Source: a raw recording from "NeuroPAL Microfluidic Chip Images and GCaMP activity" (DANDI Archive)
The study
The authors image the heads of young adult C. elegans in a microfluidic chip while presenting two odours and a salt. A separate NeuroPAL colour still image lets neurons be identified, to ask how activity across the brain represents chemical stimuli.

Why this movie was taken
It is one of many such recordings, with stimulus order varying between worms; it was not chosen for what it shows. Worm 20191104_10 (strain OH16230) is semi-immobilized. Nuclear GCaMP6s is in all neurons: round spots are nuclei, brighter when calcium rises. Pulses: 2,3-pentanedione 19.8-29.8 s, 2-butanone 79.8-89.8 s, 160 mM NaCl 139.8-149.8 s. One grey panel, spinning-disk confocal, 4 volumes/s, 3 averaged per frame (about 0.75 s), 240 frames, 0 to 179.2 s, excerpted from a longer recording. It is a maximum projection of 21 planes 1.5 µm apart, so nuclei at different depths can overlap. Pixels 0.267 µm; enlarged 2x. Fixed contrast, gamma 0.7; motion and bleaching not corrected; the picture may be rotated or mirrored. Fine specks behind the brain are probably autofluorescent gut granules. No neuron is labelled.

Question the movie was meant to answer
Does calcium in any head neurons change around each chemical pulse, and if so, which nuclei, when and in what direction?

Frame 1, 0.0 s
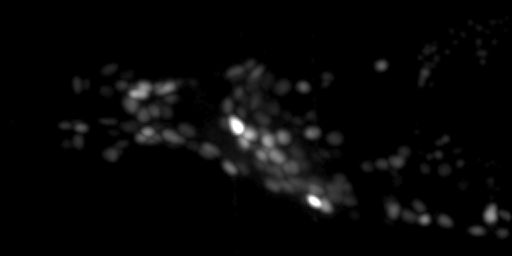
The head nervous system of a young adult worm is at its pre-stimulus baseline, about 20 s before the first odour. Neuronal nuclei lie in ganglia around the pharynx. Toward the nose, on the left, is the anterior group, with some pharyngeal neurons probably mixed in. The nearly nucleus-free gap behind it is probably where the nerve ring, the main synaptic neuropil, runs. The dense oblique mass behind that gap holds the dorsal, lateral and ventral ganglia, and the trailing ventral row is probably the retrovesicular ganglion leading into the nerve cord.

Amphid sensory neurons, whose cell bodies sit in the lateral ganglia, send dendrites to the nose and signal to interneurons and motor neurons in the ring. In other work, AWC neurons sense 2,3-pentanedione and butanone, losing calcium in odour and gaining it on removal, whereas ASE neurons respond to salt steps. The pulses test whether such responses appear and spread.

Two nuclei already stand out, one at the anterior edge of the dense mass and one at its ventral posterior end, while most neighbours are dim. They may hold high resting calcium or simply express more GCaMP6s; one frame cannot separate these. Both look saturated, so further rises there could be hidden.

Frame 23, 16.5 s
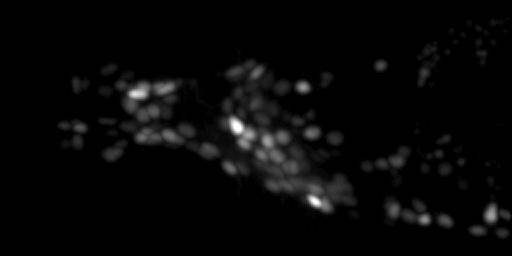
The head neurons are spontaneously active at a low level, since no odour arrives until 19.8 s. Most nuclei hold nearly the same calcium signal throughout, so the network shows no brain-wide shift.

A few cells depart from this. One nucleus at the dorsal posterior side of the dense mass creeps upward until 13.5 s, then jumps by 16.5 s while its neighbours do not, so a calcium rise in that one neuron is more likely than tissue movement. In the anterior group, one nucleus of the brightest pair gains signal while its partner dims; this may be opposite activity, or a small shift in how they overlap. A dorsal nucleus near the nerve ring brightens around 8 s and again at 16.5 s, and a small neuron in the central cluster waxes and wanes over several seconds, both perhaps fluctuating on their own. One ventral-row nucleus also fluctuates.

These changes set the background: a rise that continues into the first pulse cannot be credited to the odour alone. The two saturated nuclei stay bright for 16 s, which fits strong expression or sustained calcium rather than a brief transient.

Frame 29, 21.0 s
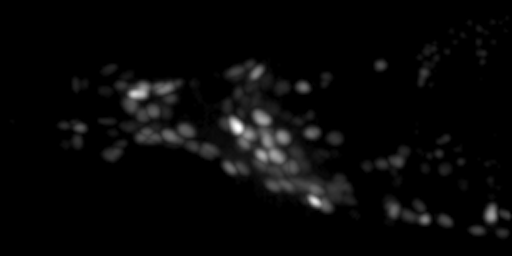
A small set of neurons in the middle of the dense ganglia raises its calcium just as 2,3-pentanedione arrives (19.8 s). By 20.2 s one large central nucleus brightens first, about doubling. By 21.0 s a formerly dim nucleus just dorsal to the cluster, still low until 20.2 s, has jumped within a single frame, with smaller rises in two of the first cell's neighbours and in a ventral nucleus of the anterior group, while the first cell has already eased.

Surrounding nuclei keep their positions, so these are calcium rises rather than movement. One neighbour, the small nucleus that fluctuated during the baseline, was already climbing from about 18 s, so its rise cannot be credited to the odour. For the others the order would fit a sensory neuron followed by downstream interneurons, but without identities and with one trial, spontaneous activation remains possible.

One nucleus between the risers dims slightly at 21.0 s, the direction expected of AWC in odour, though it is too early to call. The dorsal posterior nucleus that rose at 16.5 s is fading, so its transient belongs to baseline activity.

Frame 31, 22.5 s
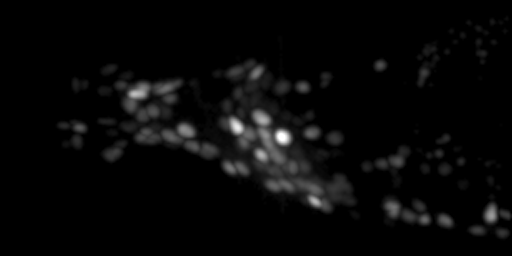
One neuron at the posterior edge of the central cluster now gives the strongest calcium response so far, 2 to 3 s into the 2,3-pentanedione pulse. Its nucleus climbs from moderate at 21.0 s to saturated at 22.5 s without moving, so its peak may be hidden. Rising in odour is opposite to the loss expected of AWC; a sensory neuron activated by odour or an interneuron released from AWC inhibition would both fit, as would coincident spontaneous activity.

The cell that rose first, the large nucleus on the responder's ventral side, is already back near its pre-pulse level, so its onset rise lasted only about 2 s; inhibition or a short-lived drive could end it. The nucleus dorsal to the cluster stays high, and the ventral nucleus of the anterior group gains further.

A wider shift also begins. Both previously saturated neurons lose calcium from about 21 s, the ventral posterior one by more than a third, together with smaller nuclei beside them and one nucleus of the ventral row, while nuclei in two ventral pairs and the front of the ventral row start to rise. Opposite changes at fixed positions argue against a focus shift. The odour may have triggered this, or it may be a coincident change of network state.

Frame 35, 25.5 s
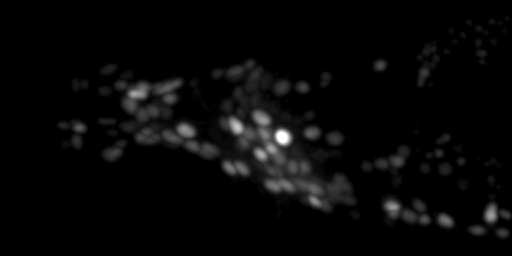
The strongly responding neuron at the posterior edge of the central cluster keeps its calcium high nearly 6 s into the 2,3-pentanedione pulse. Its nucleus stays saturated and its bright disc widens slightly, so this is a sustained rise rather than a brief spike, although GCaMP6s decays slowly and clipping hides the peak.

A second, smaller neuron in the cluster joins late: its nucleus emerges by 24.0 s and is distinct by 25.5 s, partly because the overlapping elongated nucleus around it fades. That delay would suit a downstream cell, but connection is a guess.

The wider shift deepens. The two initially saturated neurons keep dimming, and so do the small nuclei beside each of them and a ventral-row nucleus that has lost about half its signal since odour onset. Over the same seconds nuclei in the two ventral pairs and the front nucleus of the ventral row gain. Two opposed groups changing together fit a network-state change that began around odour onset, although direct odour inhibition is possible; a rebound after 29.8 s would support inhibition. The dorsal nucleus near the nerve ring also fades, consistent with its earlier spontaneous fluctuations.

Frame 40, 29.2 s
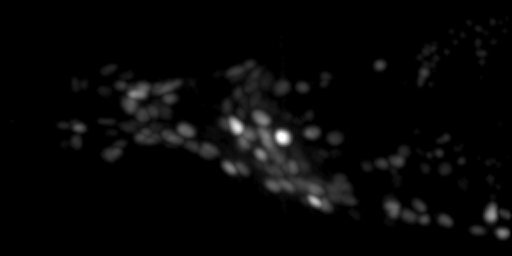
The brain switches back toward its pre-odour state before the odour ends at 29.8 s. The two initially saturated neurons, at the anterior edge and the ventral posterior end of the dense ganglia, reach their lowest calcium near 27 s and regain it together from about 28 s. Because this precedes odour removal, it weakens the odour-inhibition explanation I offered earlier; their shared fall and rise fits a common drive or coupling.

Over the same seconds the opposing set loses calcium: the late-joining central neuron has faded by 27.7 s, and nuclei of the two ventral pairs, one posterior nucleus of the cluster and the front nucleus of the ventral row also dim. The ventral nucleus of the anterior group has been falling since about 25 s. The rearmost visible ventral-row neuron instead flares at about 27 to 28.5 s. Such opposed changes in fixed positions suggest a change in motor state; in other recordings, forward and backward command circuits alternate this way, but these cells are unidentified.

The strong responder stays saturated, apparently independent of this switch and still the best candidate for an odour response.

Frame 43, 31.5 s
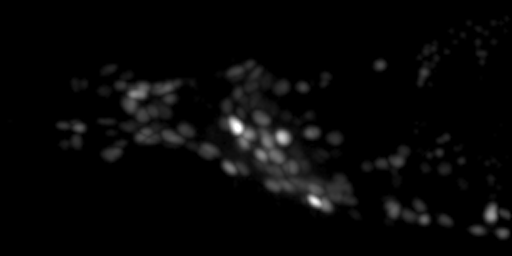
The neuron that responded most strongly to 2,3-pentanedione loses calcium as the odour ends at 29.8 s. Its nucleus is still saturated at 30.0 s, shrinks slightly by 30.7 s and is clearly dimmer at 31.5 s, without moving. Rising 2 to 3 s into the pulse and falling within 2 s of its end makes an odour-on response more likely, though this is one trial and clipping hides when the fall began. The nucleus dorsal to the cluster fades alongside it, while the ventral nucleus of the anterior group completes a fall that began near 25 s and so probably adapted or followed the network.

One neuron does the reverse: a large nucleus ventral to the responder is barely distinct at 30.0 s, emerges by 30.7 s and brightens further by 31.5 s. It appears to be the cell that rose first at 20.2 s and then faded, ending the pulse below its starting level, so a brief onset rise followed by inhibition and rebound is possible. Rebound at odour removal is known for AWC, but its identity is unknown.

The two initially saturated neurons keep gaining calcium, continuing the rise that began before removal, so this is probably network state rather than an odour-off response.

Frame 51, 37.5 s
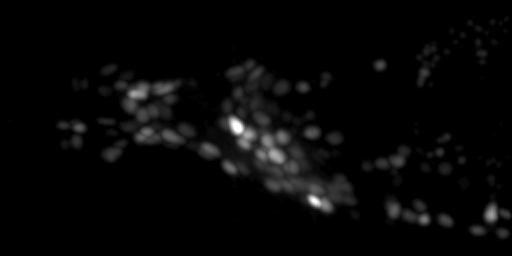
The first odour's after-effects are now diverging in neighbouring neurons. The strong responder to 2,3-pentanedione keeps losing calcium, steeply until about 33.7 s and then slowly, and by 37.5 s its nucleus is no brighter than several neighbours. This smooth decline fits activity that stopped near odour removal plus slow GCaMP6s decay, so the cell may have fallen silent earlier than its signal suggests.

The large nucleus ventral to it continues upward until roughly 34.5 s, then holds a plateau about 8 s after removal. Its loss during the pulse and sustained rise afterwards strengthen the case for an odour-off neuron, AWC being one candidate, though a spontaneous rise remains possible. A fainter large nucleus just behind it, low throughout the pulse, also gains from about 33 s, so the off response may include a second cell, perhaps its left-right partner. The smaller anterior neighbour fades after about 35 s and the nucleus dorsal to the cluster dims, so the gain is not general in the cluster.

The anterior-edge and ventral posterior neurons stay bright, and a ventral-row nucleus that dimmed with them recovers, suggesting that the network state reached around 28 s persists.

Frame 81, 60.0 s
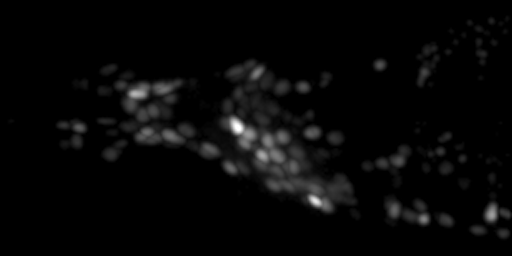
With 2,3-pentanedione gone for 30 s and butanone due only at 79.8 s, the head network settles toward baseline while a few neurons keep firing on their own. The large nucleus that gained calcium after odour removal declines gradually from about 41 s and by 60 s is close to its neighbours' level. A rise after removal followed by slow decay over tens of seconds fits an odour-off response, though one trial cannot exclude a spontaneous event. The nucleus dorsal to the cluster also keeps fading, and the strong responder stays low, with no second rise without odour.

The large cell's smaller anterior neighbour behaves differently: its calcium rises by 41 s, falls by about 49 s and climbs again from about 53 s. An elongated dorsal nucleus brightens at 41 and 60 s, dim between. No stimulus explains these repeats, so they are probably spontaneous; their overlap may reflect shared input or chance. The anterior-edge and ventral posterior neurons stay bright and the ventral row keeps its levels apart from small fluctuations, so no second network switch is evident.

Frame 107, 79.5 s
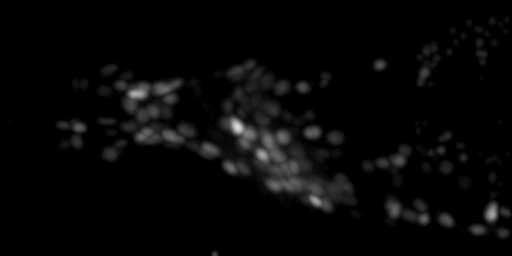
The head network is active and shifting state before butanone arrives at 79.8 s, so its baseline is not quiet. The anterior-edge and ventral posterior neurons, bright together since about 28 s, drift down slowly and then fall together from about 77 s, while several nuclei in the ventral part of the dense ganglia and one in the anterior group gain. One ventral-row nucleus has also dimmed since 60 s; others there only flicker. This repeats the pair's shared fall during the first pulse, now beginning without odour, and so supports spontaneous network state over odour inhibition.

The small neuron in the central cluster peaks near 63 s, is lowest around 72.7 s and rises again by 76.5 s. The elongated dorsal neuron falls by 66.7 s and recovers only weakly near 75 s, so their earlier overlap was probably chance. A cell just behind the anterior-edge neuron flares at 76.5 s and then drops as that neuron falls.

The putative odour-off neuron has declined and the strong odour responder stays low, leaving both able to show a butanone response.

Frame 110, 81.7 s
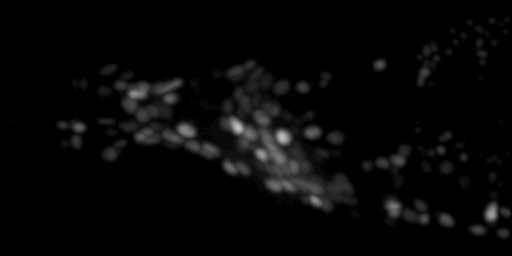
Butanone, which arrives at 79.8 s, recruits the same small set of neurons as 2,3-pentanedione, in nearly the same order. The large central nucleus that lies ventral to the strong responder, the putative odour-off neuron, brightens first by 80.2 s and is already easing at 81.0 s; the fainter nucleus behind it rises with it more weakly. The nucleus dorsal to the cluster and the ventral nucleus of the anterior group then rise, the dorsal one much less than in the first pulse, and the strong responder climbs from 81.0 s to be very bright by 81.7 s. The front nucleus of the ventral row also gains a little.

This repetition makes chance activation unlikely. A brief onset cell followed by slower, growing ones suggests sensory input passing into a circuit, though slower sensory neurons are equally possible. Both pulses also switch fluid flow, so a mechanical response remains possible; the salt pulse should help separate these.

The small nucleus beside the anterior-edge neuron fades again, and so does an elongated one just anterior to the responder. Both were already falling before onset together with the anterior-edge and ventral posterior neurons, so they more likely follow network state than odour inhibition.

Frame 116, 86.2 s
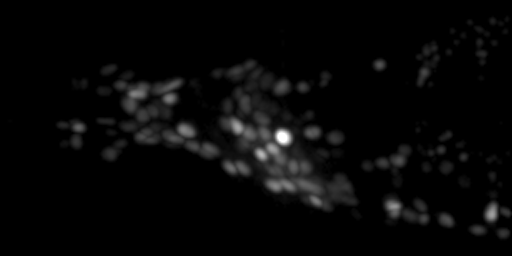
The strongest odour responder holds its calcium high through butanone, much as it did for 2,3-pentanedione. Its nucleus climbs quickly to saturation by 83.2 to 84.0 s, then stays clipped through 86.2 s, so a plateau cannot be told from a continuing rise. Responding to two odours fits a broadly tuned sensory neuron or an interneuron receiving shared odour input, though flow sensing is still possible.

The late response also repeats. A small nucleus in the central cluster emerges at about 84.7 s and is distinct by 86.2 s, roughly 5 s after onset as before, while the elongated nucleus overlapping it fades. One cell may be gaining calcium as its neighbour is inhibited, but part of the emergence is simply unmasking.

The nucleus dorsal to the cluster fades to a low plateau well before removal, so its butanone peak is briefer, perhaps through adaptation. The state shift that began before the pulse deepens: the anterior-edge and ventral posterior neurons and one ventral-row nucleus keep dimming, while nuclei of both ventral pairs and the front of the ventral row gain. The late small neuron also joined the first odour's shift, so state may explain its timing as well as odour.

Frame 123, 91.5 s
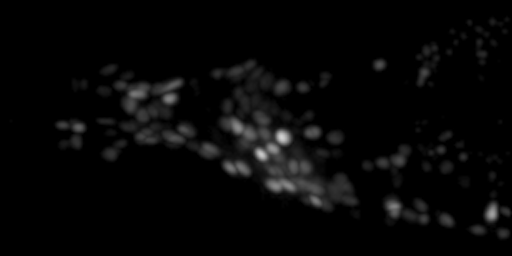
The strong odour responder loses calcium soon after butanone ends at 89.8 s. Its nucleus stays saturated through 90.0 s, softens by 90.7 s and is clearly dimmer at 91.5 s, nearly the same timing as after 2,3-pentanedione. A rise and fall that follow both pulses strengthen the case for an odour-on response, though flow switching is not excluded. The nucleus dorsal to the cluster gives a small second rise at 90.7 s, as if it also registers the change itself.

The ventral nucleus of the anterior group falls earlier, declining from about 84.7 s, so its response probably adapts while odour is present, again as in the first pulse.

Two small central neurons stay active through removal. The late-joining one has held a plateau since about 87 s, whereas it had faded before the first odour ended; the neighbouring cell that fluctuated between pulses keeps gaining. Both outlast the odour, as do the ventral pairs, so network state probably contributes.

The putative odour-off neuron shows no clear rise by 91.5 s, whereas it was already brightening at this delay after the first odour, which weakens a general off response. A nucleus near the nose brightens at 91.5 s, too recently to interpret.

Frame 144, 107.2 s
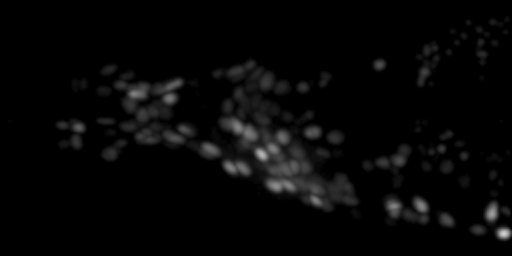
Butanone removal is followed by a weak calcium rise in a large, faint nucleus behind the putative odour-off neuron. It is barely distinct at 91.5 s, emerges by 94.5 s, holds from about 95 to 100 s and has faded by 107.2 s. It rose after the first odour too and, like its neighbour, gave a brief onset rise in both pulses, so it is a repeatable candidate for an off response; AWC remains one possibility. The brighter off neuron of the first pulse, by contrast, stays low throughout, so its removal response did not repeat. The altered network state may hold it down. The strong responder falls steeply by 94.5 s and then levels off, repeating its earlier decay.

Two ventral-row neurons then activate about 9 s after removal. The rearmost visible one jumps from dim to saturated between 97.5 and 99.0 s and is already declining by 107.2 s; one farther forward rises more gradually, to a peak near 104 s. Their neighbours barely change, so this is selective recruitment, probably motor-related network activity rather than a direct odour response. The small central neuron fades gradually, and one dorsal nucleus rises only by 107.2 s.

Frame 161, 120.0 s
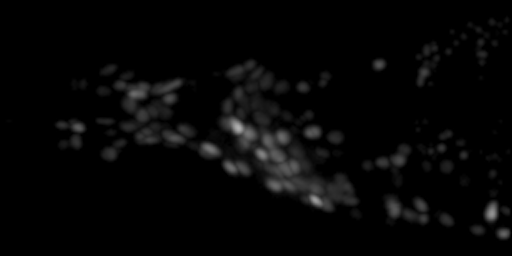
The head network switches state again from about 118 s, about 30 s after butanone ended and 20 s before salt. The anterior-edge and ventral posterior neurons brighten together after holding low, steady calcium since 107 s. This second joint rise, with no pulse under way, strengthens the case for internal coupling rather than odour inhibition and rebound. Over the same seconds, the front nucleus of the ventral row, nuclei in the two ventral pairs and a nucleus of the anterior group lose calcium, again suggesting opposed groups, perhaps linked to motor state.

Other neurons change more slowly. The two ventral-row neurons that activated after butanone decline together, each having lost more than half of its rise by 118 s and falling further as the switch begins, so they probably share the outgoing state. The small central neuron keeps fading. The large first-pulse off neuron behind it emerges from about 111 s, more than 20 s after butanone ended and without a stimulus, so it can also rise with the network or on its own. The strong odour responder remains low and steady, consistent with its stimulus dependence.

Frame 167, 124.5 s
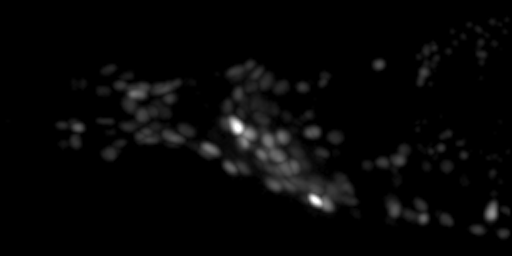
The network state switch that began just before 120 s completes, about 15 s before the salt pulse. The anterior-edge and ventral posterior neurons gain calcium steadily together and look clipped by about 122 to 124 s, so any later rise is hidden. They are not alone: a small nucleus beside the first and another just behind the second also brighten, as does one ventral-row nucleus, the same companions that dimmed with them in the first pulse.

An opposing set loses calcium, including the posterior cell of the forward ventral pair, both cells of the pair behind it and several ventral-row nuclei, among them the two that activated after butanone. Slow GCaMP6s decay would make even an abrupt silencing look gradual. Opposite changes in fixed positions fit mutually inhibiting motor circuits, though which state this is remains unknown.

The small nucleus beside the anterior-edge neuron has now both fallen and risen with that neuron, in and out of odour, so network state explains it better than odour inhibition. The strong odour responder stays low.

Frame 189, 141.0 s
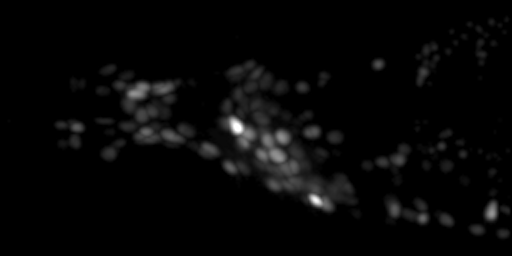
Salt (160 mM NaCl) arrives at 139.8 s in a network that has held its state since 124.5 s: the anterior-edge neuron stays clipped, its ventral posterior partner stays bright and the ventral row barely changes. Against this steadier baseline, two large neurons in the central cluster respond within about 1 s. The putative odour-off neuron rises first, by half at 140.2 s, and is already easing at 141.0 s, with a weaker rise in the faint nucleus behind it. The strong odour responder, at the cluster's posterior edge, is flat until 140.2 s and climbs by 141.0 s.

This is the order seen at both odour onsets, so salt engages the same cells. Shared flow sensing, broad chemical sensitivity or a common interneuron could explain that; a purely odour-specific response could not. Such speed in the first cell, and its repetition for three different chemicals, makes a mechanical component from the valve switch plausible.

No clear response appears in the ventral nucleus of the anterior group that rose in both odours. Several other anterior-group nuclei brighten slowly, but they were doing so well before salt. One dorsal nucleus dims from about 138 s, probably spontaneously.

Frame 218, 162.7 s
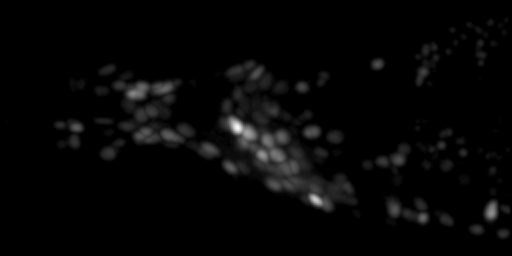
Salt drives the two large central neurons in opposite directions. The strong odour responder goes from moderate calcium at 141.0 s to near saturation by 143.2 s, eases slightly by 148.5 s while salt is still present, then falls to its neighbours' level by about 155 s. The large nucleus ventral to it, after its brief onset rise, drops well below its pre-salt level by 144.7 s, stays low through 148.5 s, re-emerges by 151.5 s, peaks near 154 s and declines slowly. A brief onset rise, suppression and rebound is the sequence it showed for 2,3-pentanedione. The fainter nucleus behind it also falls in salt and rises after removal, more weakly and later.

All three pulses now engage the responder, so it is not odour-specific; broad chemical sensitivity or flow sensing would fit. In other work ASEL rises to salt upsteps and ASER to downsteps (PMC6333676), and AWC, ASE and AWB can all be activated by odour removal (PMC4577979), so several sensory cells rival AWC for the off neuron.

The nucleus dorsal to the cluster rises briefly and weakly at salt onset. The ventral row changes little and the anterior-edge and ventral posterior neurons only drift down, so no network switch accompanies these responses.

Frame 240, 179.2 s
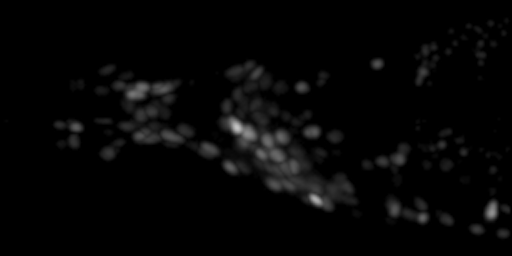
The network relaxes for about 30 s after salt with no sign of a second stimulus-like response. The strong responder stays near its neighbours' level, as it did between the earlier pulses, so all three of its large rises fall within pulses. The putative off neuron, just ventral to it, eases only slightly from its post-salt level, fitting slow recovery plus GCaMP6s decay.

Its smaller anterior neighbour holds until about 171 s, then drops by 174 s. With no pulse under way, this adds to the evidence that this cell fluctuates spontaneously. The elongated dorsal nucleus is bright to 165.7 s, low by 168 to 171 s and partly recovered by 179.2 s, so it too is probably active on its own.

The anterior-edge neuron loses calcium gradually and its ventral posterior partner dims a little, but the ventral row barely changes. This could be early drift toward another state or bleaching; no full network switch is visible before the excerpt ends.

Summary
Chemicals reaching the worm's nose excite or inhibit sensory neurons, whose signals spread through interneurons in the nerve ring and change nuclear GCaMP brightness. Here, small stimulus-timed responses appeared on top of an already active network. One central neuron rose strongly during 2,3-pentanedione (saturated by 22.5 s), butanone (83 s) and salt (143 s), falling around or soon after the end of each pulse. A large neuron just ventral to it rose first and briefly at every onset (20.2, 80.2 and 140.2 s). In pentanedione and salt it then fell below its starting level and rebounded after removal (from 30.7 and 151.5 s); after butanone it did not rebound. A fainter large nucleus behind it gave weak onset rises and rose after all three removals. The nucleus dorsal to the cluster rose in all three pulses, less each time.

Separately, two bright neurons, at the anterior edge and ventral posterior end of the dense ganglia, rose and fell together with several companions, while nuclei in two ventral pairs, part of the ventral row and one anterior nucleus did the opposite. The pair fell from about 21 s, recovered from 28 s, fell again from about 77 s and rose from about 118 s. This is probably internal, perhaps motor-related, state.

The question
The movie answers it largely, but without names. Calcium clearly changed around every pulse. The strong responder rose each time and was falling by 31.5, 91.5 and 148.5-155 s. The large nucleus ventral to it showed a brief onset rise each time, then suppression and rebound for pentanedione and salt. The faint nucleus behind it showed off rises each time. The dorsal nucleus rose each time, and the ventral nucleus of the anterior group rose in both odours but not in salt. Most nuclei changed little or followed network state.

One trial per chemical, clipping, overlap, bleaching and possible flow sensing leave chemical specificity and exact amplitudes unresolved. The dorsal nucleus's decline could reflect order as much as chemical.

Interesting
1. The strong responder reached or neared saturation for two odours and salt. It could be a broadly tuned sensory neuron, a shared interneuron or a flow sensor. I am confident of the repeat, but not of its cause. Among nuclei located in four other worms of this dataset, none rose strongly to all three pulses, so switching flow does not do this in every animal. Elsewhere, buffer-to-buffer switches do evoke weaker but similar responses in on and off neurons (PMC13661047). Such switches here, NeuroPAL identification and *unc-13* mutants, where synaptic transmission is largely blocked, would separate flow, sensory and relayed responses.

2. The two bright neurons changed together, with others opposed (correlation about 0.96 between them between pulses, although the brighter one clips). One switch began within about 1.5 s of pentanedione, one about 2 s before butanone, one about 20 s before salt, and none at salt, so odour may bias the state but is not needed. They may share input or be electrically coupled. I am confident of the covariation, less of its mechanism. Longer unstimulated recordings, gap-junction mutants and silencing of one cell would help.

3. The first neuron to respond rose at all three onsets for only 1 to 2 s before the others. Its rise for chemically different stimuli suggests a pressure or flow transient, or a fast sensory input that is soon inhibited; confidence in the order is high, in the cause low. Its missing rebound after butanone, when the network was in the other state, may mean that state gates it. Repeated pulses in each state and unclipped traces would test this.

